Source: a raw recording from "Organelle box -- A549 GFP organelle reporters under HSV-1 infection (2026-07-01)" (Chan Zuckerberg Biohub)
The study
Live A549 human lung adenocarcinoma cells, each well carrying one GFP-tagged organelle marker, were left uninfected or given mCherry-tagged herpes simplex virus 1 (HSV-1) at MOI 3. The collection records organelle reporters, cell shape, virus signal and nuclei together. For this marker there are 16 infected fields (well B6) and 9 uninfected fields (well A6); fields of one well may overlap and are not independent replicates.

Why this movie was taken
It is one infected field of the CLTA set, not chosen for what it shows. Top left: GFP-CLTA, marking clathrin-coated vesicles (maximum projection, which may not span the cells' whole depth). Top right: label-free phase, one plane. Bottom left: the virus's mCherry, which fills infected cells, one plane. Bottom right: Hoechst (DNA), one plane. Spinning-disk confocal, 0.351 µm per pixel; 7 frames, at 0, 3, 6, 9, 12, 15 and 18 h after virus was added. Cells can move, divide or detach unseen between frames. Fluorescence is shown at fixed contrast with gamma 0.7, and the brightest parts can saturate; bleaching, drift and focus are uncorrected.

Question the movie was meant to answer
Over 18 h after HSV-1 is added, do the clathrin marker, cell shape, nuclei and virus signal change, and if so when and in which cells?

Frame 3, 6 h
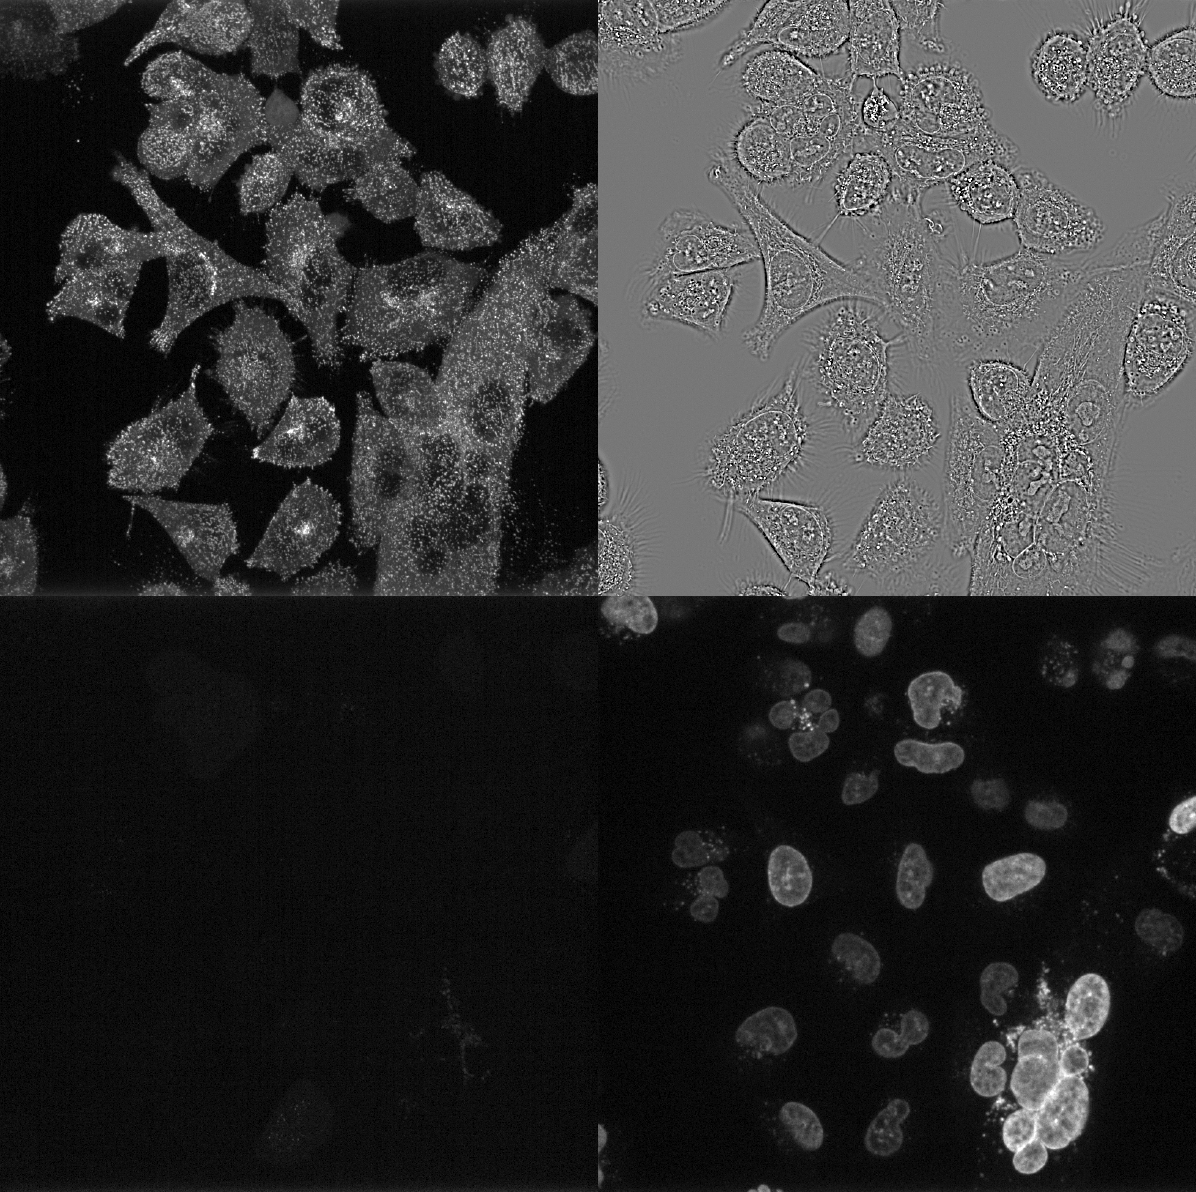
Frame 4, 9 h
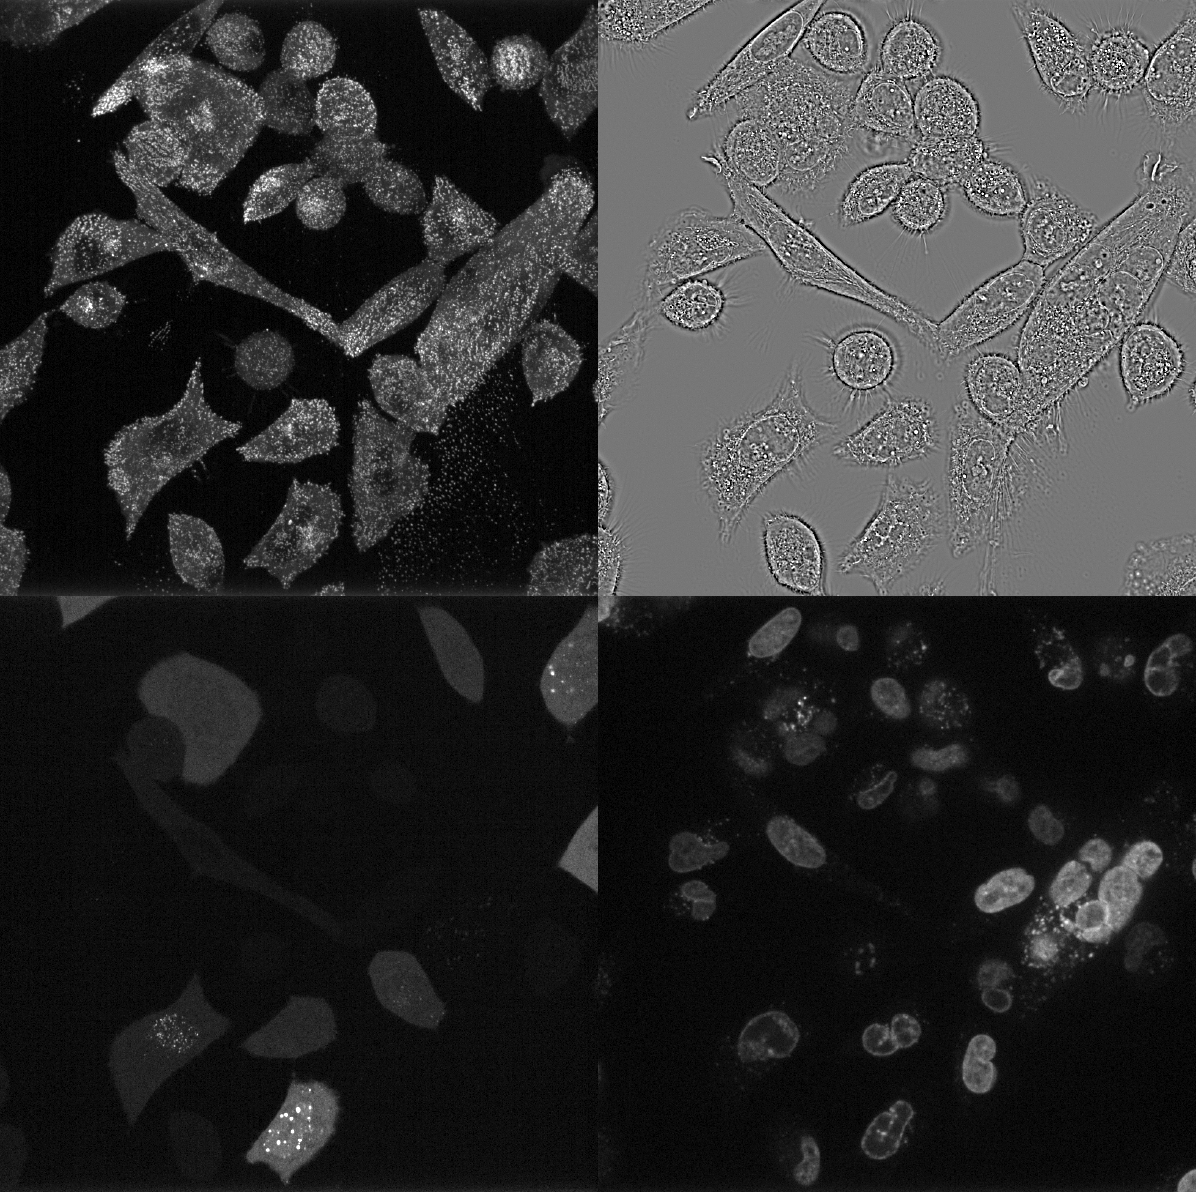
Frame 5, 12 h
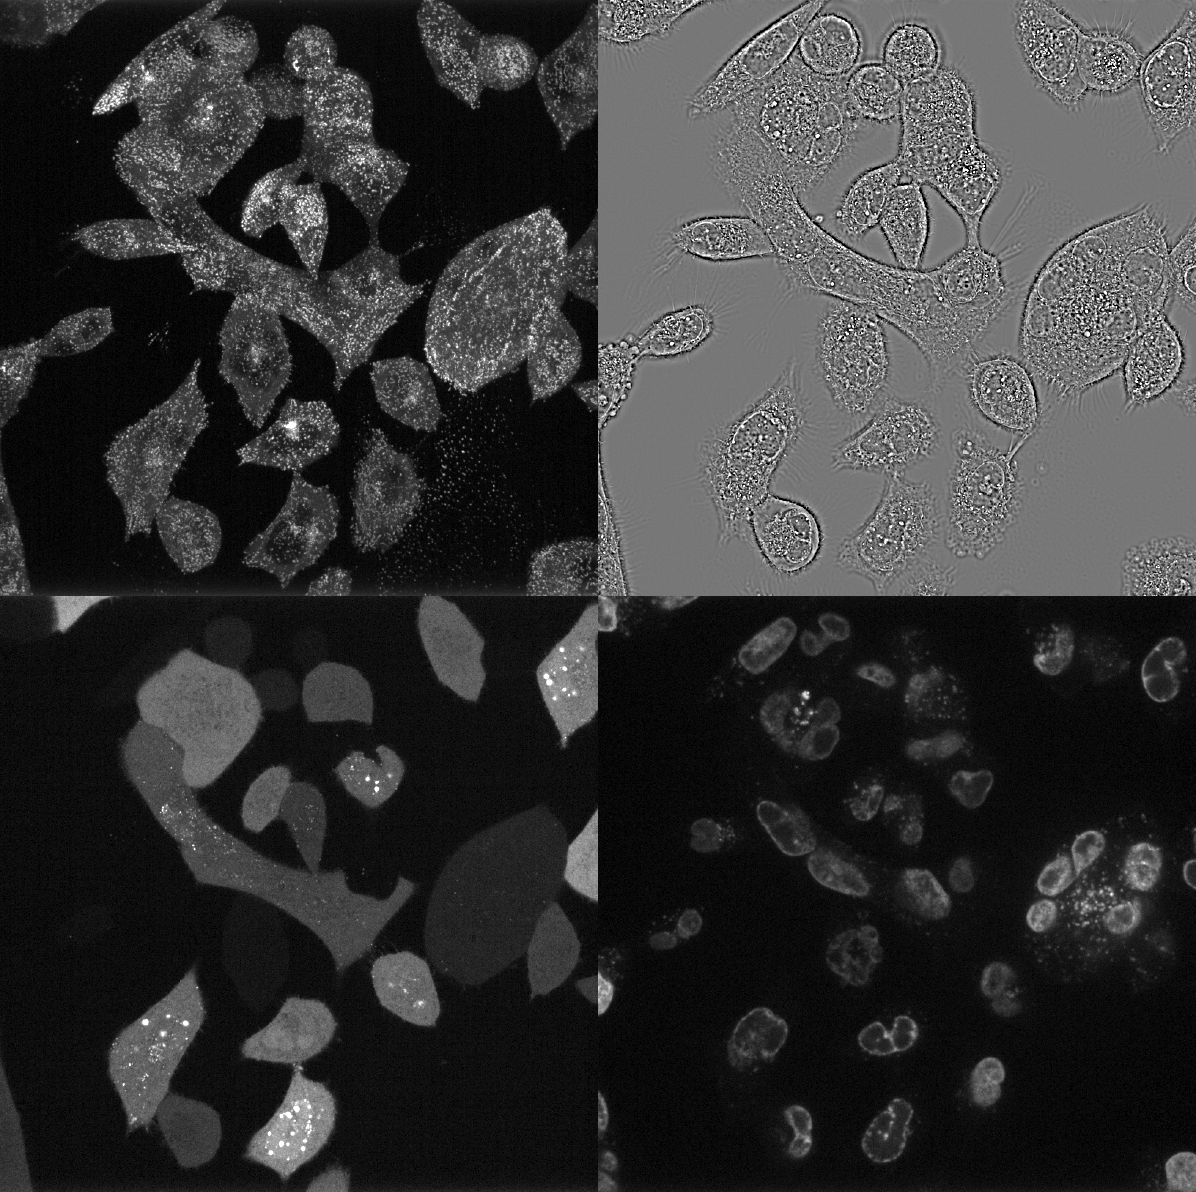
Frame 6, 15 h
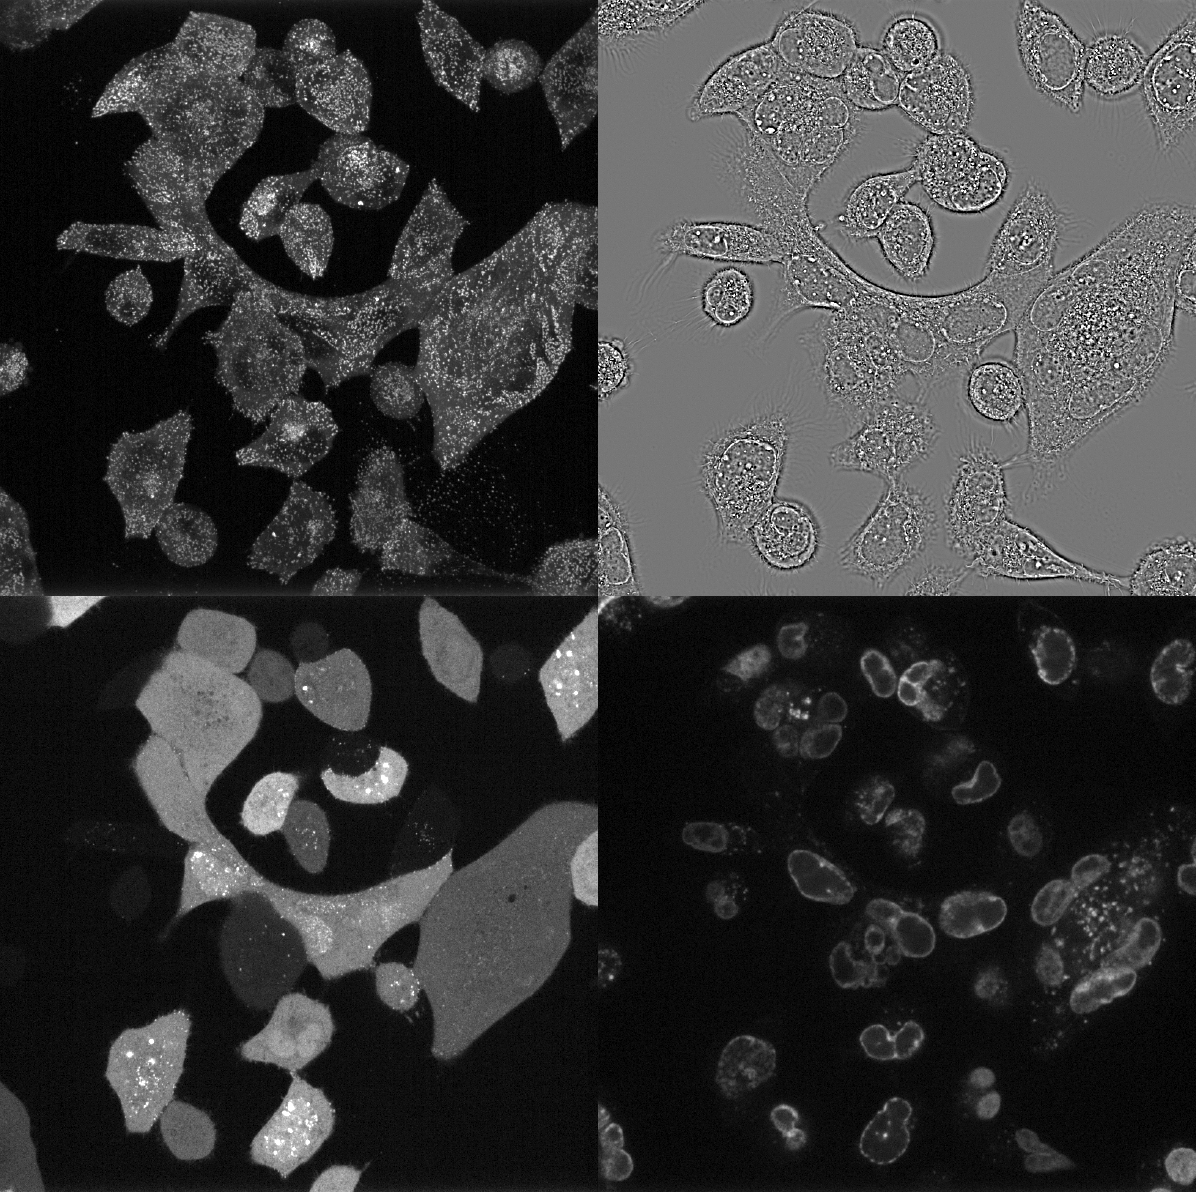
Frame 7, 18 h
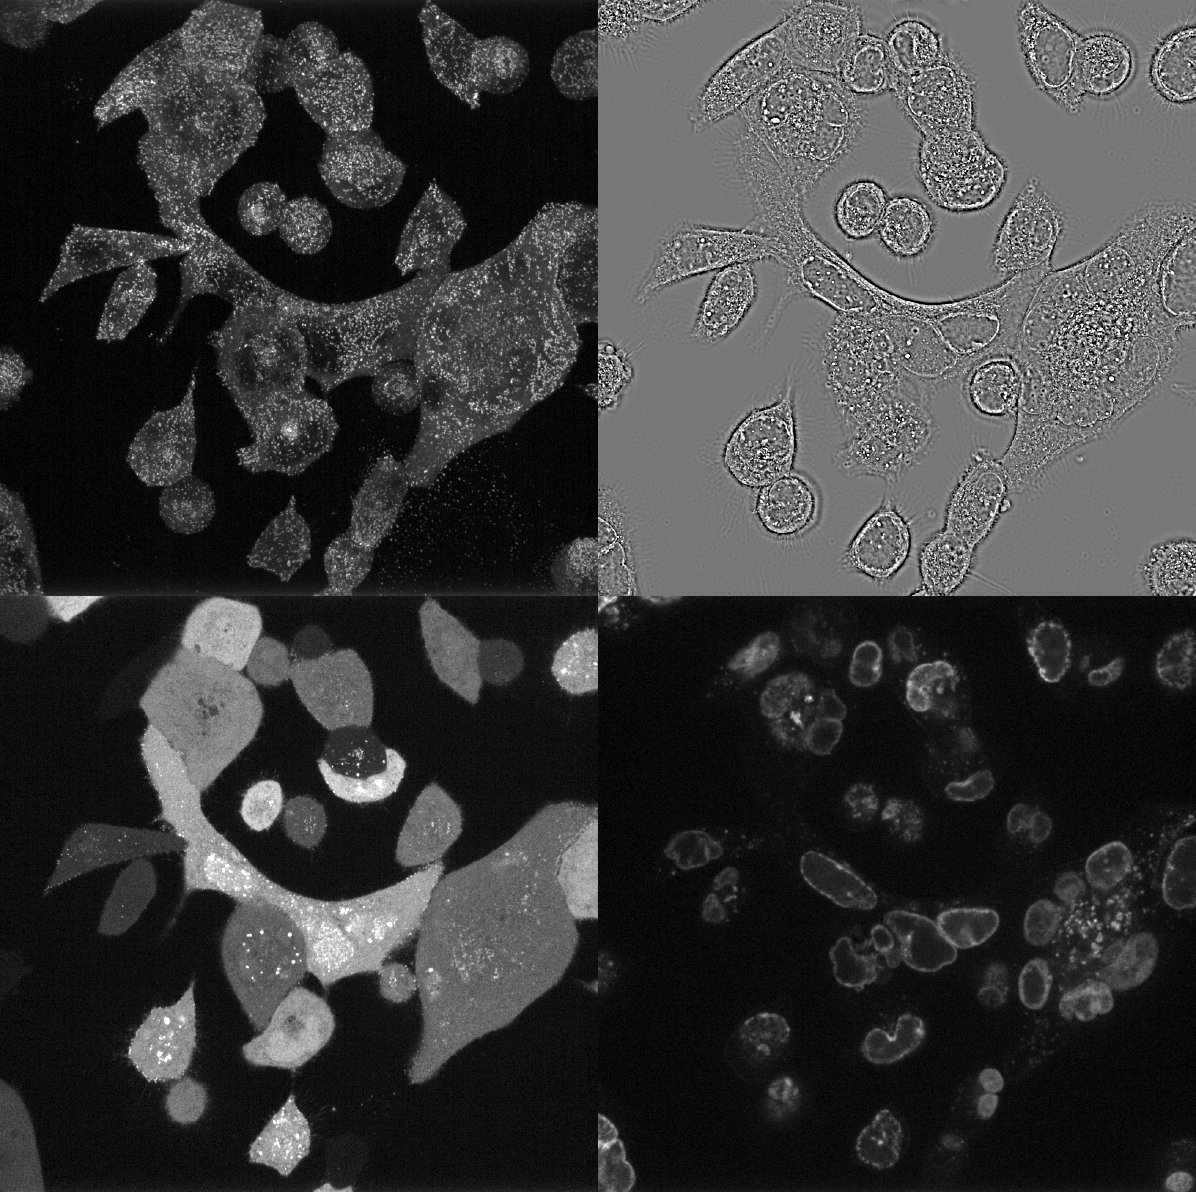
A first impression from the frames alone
Clathrin puncta stay fixed on the substrate for hours after the giant cell has withdrawn. Seen: as the giant cell pulls away between 6 and 9 h, it leaves a broad field of GFP-CLTA puncta outside any cell outline in phase. Many are still there at 12, 15 and 18 h. Known: ordinary clathrin-coated pits last about a minute, whereas flat clathrin lattices tied to integrin αvβ5 adhesions are long-lived. Inference: virus-associated retraction may tear off adherent ventral membrane with its clathrin lattices, leaving a print of the cell's adhesions. If so, infection exposes a stable, adhesion-linked clathrin pool and sheds membrane that might also carry viral material.

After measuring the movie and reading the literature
Retreating giant cell leaves fixed clathrin dots behind
When one very large multinucleate lung cancer cell in a herpes-treated well pulled away, it left a field of clathrin dots that held their positions for up to nine hours (82 of 140 traced in every later frame), and many of them line up with dots seen under the cell before it left.

What the dots are made of, and whether virus matters, cannot be tested here: there is no membrane, integrin or AP2 label, frames are 3 h apart, and uninfected cells rarely bared ground.

What is seen is clear. One multinucleate giant cell withdrew and left a field of GFP-CLTA dots, 275 in the largest bared patch, or 137 per 1000 µm², against 0.3 on ground no cell had covered. They stayed put: 82 of 140 dots at 9 h could be traced in every later frame to 18 h, against about 6 by chance; 58 could not. Of 279 dots lying where the cell had been at 6 h, 57% matched a dot there at 6 h and 50% at 3 h, against about 20% by chance; none of this held at 0 h. So many, not all, appear to have been fixed under the cell before it left. Long-lived flat clathrin lattices at αvβ5 adhesions behave this way and ordinary pits do not, so lattices left with scraps of membrane are my best explanation (about 65%). Beads on broken retraction fibres, which phase shows at 6-9 h, are the main rival. Slightly raised background and phase texture in the print fit residual membrane, and do not fully exclude a very thin sheet.

The projection cannot make dots on bare ground, though it hides their height and adds chance matches inside cells, which the shifted-copy baseline accounts for.

The first reader's viral cause is not supported. The giant cell had hardly any mCherry as it left and brightened later, although the reporter can lag. A 22-dot trail in infected field B6_14 was already present at 0 h and stayed in place. Three uninfected fields showed no broad print, but together they bared about a tenth of the area. Nor is the dense print general: of 55 listed vacated patches in three infected fields, only the giant cell's two exceeded 60 per 1000 µm². Viral cargo is untested.

The record has no paper. The nearest paper opened, PMC10920918, shows integrin scaffolds persisting and being reused after retraction, but reports that clathrin leaves adhesions outside the attached area in mitotic rounding. Virus-bearing footprints of dying infected A549 cells are also published. What remains as new is clathrin signal on vacated ground for hours, in one cell. Making uninfected cells retract under TIRF, with β5, AP2 and a membrane dye, would settle it.

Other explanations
1. Beads on broken retraction fibres (retractosomes or migrasomes carrying GFP-CLTA), about 25%. For: fibres in phase at 6-9 h over part of the print; the B6_14 trails are linear. Against: the field is two-dimensional and many dots match positions under the spread cell at 3 and 6 h; PMC10920918 saw hardly any AP2 on migratory fibres. Both may coexist.
2. A very thin sheet still attached, about 6%. For: slightly raised GFP background and phase variance. Against: no sheet edge in phase, no mCherry rise in the print when the cell turns positive.
3. Apoptotic footprint (PMC12528690), about 3%. Against: the cell re-spreads over the print and turns mCherry-positive at 12-18 h.
4. Settled fluorescent debris, about 1%. Against: 0.3 dots per 1000 µm² on never-covered ground.
5. Camera pattern or repeated frames: excluded. Dots follow drift of 1-2 px and cells differ between frames.
Processing: maximum projection cannot create dots on bare ground, but it hides their height and stacks dots from all depths in the 3 and 6 h cell, which raises chance matching; the shifted-copy baseline accounts for that. Gamma and reduced size limit dot size and brightness estimates. The one-plane phase view could miss a thin sheet.

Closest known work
Nearest, PMC10920918 (passages opened): αvβ5 scaffolds persist in plaques and retraction fibres after retraction and are reused on re-spreading; broken fibres leave 'footprints'. Same: stable adhesion remnants and re-spreading. Differs: integrin and stonin1 persist, hardly any AP2 is on retraction fibres, and clathrin completely dissociated from plaques outside the attached area in mitotic rounding. Left as new: clathrin signal itself staying on vacated ground for hours, in one cell.
PMC10225744 (passages opened): long-lived flat lattices at reticular adhesions, under attached cells.
PMC5511353 (passages opened): plaques associate with the substrate and oppose migration; no spontaneous print in the passages read.
PMC12528690 (passages opened): apoptotic A549 cells with influenza leave membrane footprints that can hold virions; no clathrin print in the passages read.
PMC11473597 (passages opened): migrasomes and retractosomes, including cited HSV-2 virions in migrasomes; no clathrin passage returned.
PMC9234671 and PMC13522860 (passages opened): lattices, no residue passage.
PMC10436035 (HSV-2 migrasomes) and PMC6605790 (clathrin-containing adhesion complexes) could not be opened.

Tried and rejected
A first batch analysis gave no output and was rerun smaller. A narrow drift search failed on the B6_14 trail; a wider one recovered it.
Measurements against a strong reading: 58 of 140 dots not traced to 18 h; 59% of in-cell dots at 6 h unmatched at 9 h, and no match above chance at 0 h; in 53 of the 55 listed vacated patches over 150 µm² (three infected fields, up to 12 h, at most ten per interval) density was 60 per 1000 µm² or less, and the two above it, 93 and 137, both belong to the giant cell; in-cell matching over 3 h in uninfected fields was only 20-30% against 16-18% (offset maxima 20-24%), so a stable pool there is only suggested and one interval was not above the maximum; a rounded cell in uninfected A6_3 at 12 h sat in a nearly empty gap (1 dot in 404 µm²).
Not used as evidence: uninfected vacated densities (1-25 per 1000 µm²), because the areas are tiny and include cell-edge fringes and bridged gaps.
Dropped from the first draft: 'most' dots already in place under the cell; the counts support 'many'.

